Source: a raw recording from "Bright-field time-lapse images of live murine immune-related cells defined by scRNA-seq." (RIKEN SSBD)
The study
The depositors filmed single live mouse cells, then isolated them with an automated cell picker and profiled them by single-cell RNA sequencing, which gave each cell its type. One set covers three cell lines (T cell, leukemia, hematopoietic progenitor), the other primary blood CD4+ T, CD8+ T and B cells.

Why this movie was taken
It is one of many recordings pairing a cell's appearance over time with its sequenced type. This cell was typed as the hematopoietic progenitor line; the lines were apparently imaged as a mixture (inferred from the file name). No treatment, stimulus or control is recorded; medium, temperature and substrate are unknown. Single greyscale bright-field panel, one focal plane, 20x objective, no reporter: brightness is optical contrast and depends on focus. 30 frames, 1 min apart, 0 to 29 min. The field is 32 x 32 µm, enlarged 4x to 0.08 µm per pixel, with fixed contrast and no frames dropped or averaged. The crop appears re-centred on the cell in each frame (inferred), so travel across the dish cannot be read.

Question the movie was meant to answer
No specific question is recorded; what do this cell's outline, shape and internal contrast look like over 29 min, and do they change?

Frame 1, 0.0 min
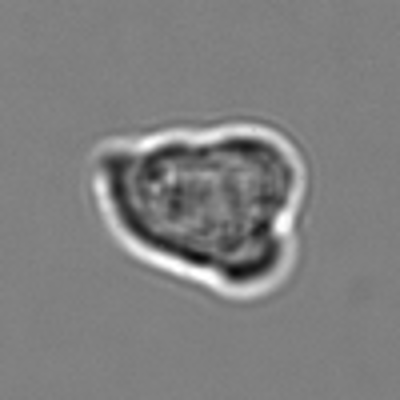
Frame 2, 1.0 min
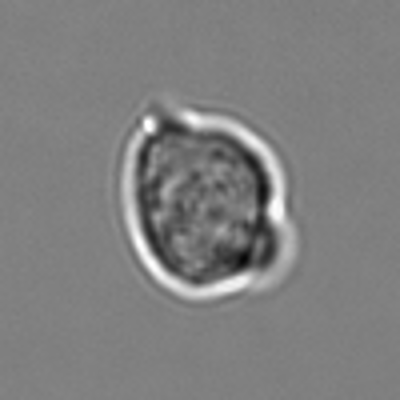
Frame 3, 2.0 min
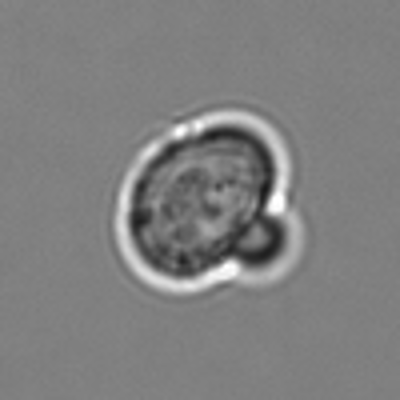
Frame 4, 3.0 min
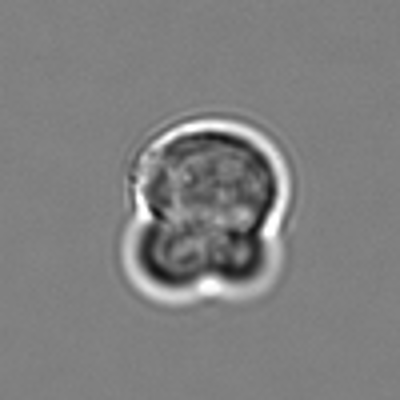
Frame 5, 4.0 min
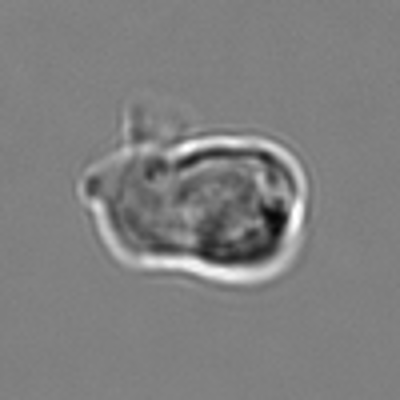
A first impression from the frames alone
A hidden front-rear axis: thin protrusions form far from the bulky or dark end almost every time, even as that axis turns. The notes conclude that no stable front persists. Measured relative to the cell rather than the dish, thin and bulky structures look anti-correlated. In the frames, the tip at 0-1 min faces the lobe. The sheet and spike at 4-5 min lie away from the dark end, and the pale crescent at 6 min faces the dark mass. The scalloped margin at 14 min and the two thin corners at 17 min are roughly 90-130 degrees from the dark cap. The projections at 21 and 24 min are nearly opposite the lobe or tapered end. The dark or bulky end itself shifts from one side (0-5 min) round to another (7-18 min) and then settles beside it (19-27 min). Blood cells are known to keep a protrusive front and a contractile rear. The inference is that this cell keeps such an axis while turning, so apparent loss of polarity could be rotation. The 28-min tapered end, which is blunter, is not clearly part of the pattern.

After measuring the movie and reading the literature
Thin projections form away from the bulky end
In one filmed mouse blood-progenitor cell, thin projections lay more than 90 degrees from the dark or bulky end in 12 of the 13 frames showing both, and that end usually lay behind the cell's last three minutes of travel, but whether one axis persists while turning was not shown.

The first reader proposed that this progenitor cell hides a front-rear axis: thin protrusions form opposite a bulky or dark end, even as that axis turns.

What counts against it comes first. Only 13 of 30 frames show both ends, and seven of these fall in the first seven frames. During the long turn (frames 8-19) only four are scorable, and there the ends are sideways, 85-132 degrees apart. Shuffling pairings within three time blocks gives p=0.058, and forbidding separations below 75 degrees gives p=0.12. Automated scoring found no opposition over all frames by one measure. No marker was imaged.

What is seen: after shuffling, rotating and flipping frames, thin and bulky ends were more than 90 degrees apart in 12 of 13 frames. I had seen the frames in order, so blinding is partial. One leukemia cell of five other movies shows 19 of 20, though mostly in one fixed direction. The other four, including all three progenitor cells, lack a clear bulky end and cannot test it.

Re-centring had seemed to hide travel, but faint fixed background lets it be recovered to about a pixel. The cell moved 17 um net; a static control moved 0.3 um. The bulky end lay away from the previous three minutes of travel in 19 of 22 frames, whichever definition of centre is used (19 of 23 for the other two), beyond all circular time shifts. That suggests a rear. Yet it does not predict the next minute (12 of 21), and at 4-6 min the cell moved dark-end first before the dark mass jumped 123 degrees. The leukemia cell shows no relation to travel (15 of 25).

Could processing produce this? Crops are not rotated, duplicated or averaged, and re-centring cannot rotate the axis. A single focal plane does couple darkness to thickness: a round control gives strong automated opposition. Geometry also keeps thin edges off lobes. These explain part of the effect and are not fully excluded.

The likeliest account (about 55%) is an ordinary, weakly held leukocyte front and rear. A persistent axis that rotates is possible from 6 to 21 min, when steps are 34 degrees or less, but dissolving and rebuilding fits the first six minutes as well or better. Uropod identity and cause are untested. The nearest opened work describes neutrophils steering an existing front rather than repolarising; human progenitors and leukemia cells also polarise. The record reports none of this. What remains new is one more cell, measured without labels. Faster imaging with F-actin and a uropod marker would decide.

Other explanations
1. Labile polarity, dissolved and rebuilt, rather than one axis turned (about 30%). For: 52-, 80- and 123-deg dark-end steps in the first 6 min, dark-first travel at 4-6 min, no prediction of the next step, only 85-132 deg separations in frames 8-19. Against: steps of 34 deg or less from 6 to 21 min; in leukemia both ends shift together (16-22 min: thin 263 to about 300-319, dark 73 to about 128-149).
2. Thin parts at the rear (retraction fibres), about 5% as the main account, likely for the 5-min spike. Against: thin end away from previous 3-min travel in only 2 of 10 frames.
3. Optics and geometry (about 10%): thick parts are dark and thin edges cannot sit on a lobe. For: round control -0.83 on the automated metric; 75-deg exclusion p=0.12; within-block p=0.058. Against: discrete outline structures are seen, and the 8 clearer frames keep p=0.03 at 75-deg exclusion.
4. Passive rolling or drift of a lobed cell: substrate unknown, not excluded in frames 8-19, when travel was small. Against: static control does not drift (another plate, so local flow is untested).

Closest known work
Nearest: PMC8595366 (passages opened): polarised neutrophils often steer the original front through a U-turn instead of repolarising; weakly polarised HL60 cells can be reversed. Same: keeping versus reversing an axis. Differs: neutrophil-like cells, chemoattractant, microchannels, reporters.
PMC2794375 (passages opened): cultured human CD34+ progenitors form leading and trailing edges, with flotillin, moesin, CD43, CD44 at the uropod. Differs: human primary cells, no angles over time in the passages read.
PMC7010256 (passages opened): 10-38% of cultured CLL cells polarise spontaneously, like HSPCs. Differs: human, fractions rather than single-cell time courses.
PMC9763939 (passages opened): B-leukemia lines with pronounced uropods under confinement.
PMC2808253 (abstract only): T cells without stable uropods bleb and persist less; relevant to rival 1.
Left as new: one unlabelled mouse progenitor-line cell with angles and recovered travel; nothing new in kind.

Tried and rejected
Automated halo/darkness axis: misses lobes, follows internal texture, +0.05 over all main frames, -0.83 in a featureless round control. Thin end as predictor of travel: not significant. Dark end behind travel in leukemia: no relation. Within-block shuffle: p=0.058. Centre definition as the cause of the travel result: not so; crop centre and inscribed centre agree at 3 min, but at 1 min the crop-centre rank weakens to 0.07. Registration failed in progenitor plate2_31 and was inconsistent in plate5_46, so travel could not be tested there; one 5-frame registration of the leukemia movie failed. The background may be camera dust rather than dish features; the static control limits the error in one plate only.

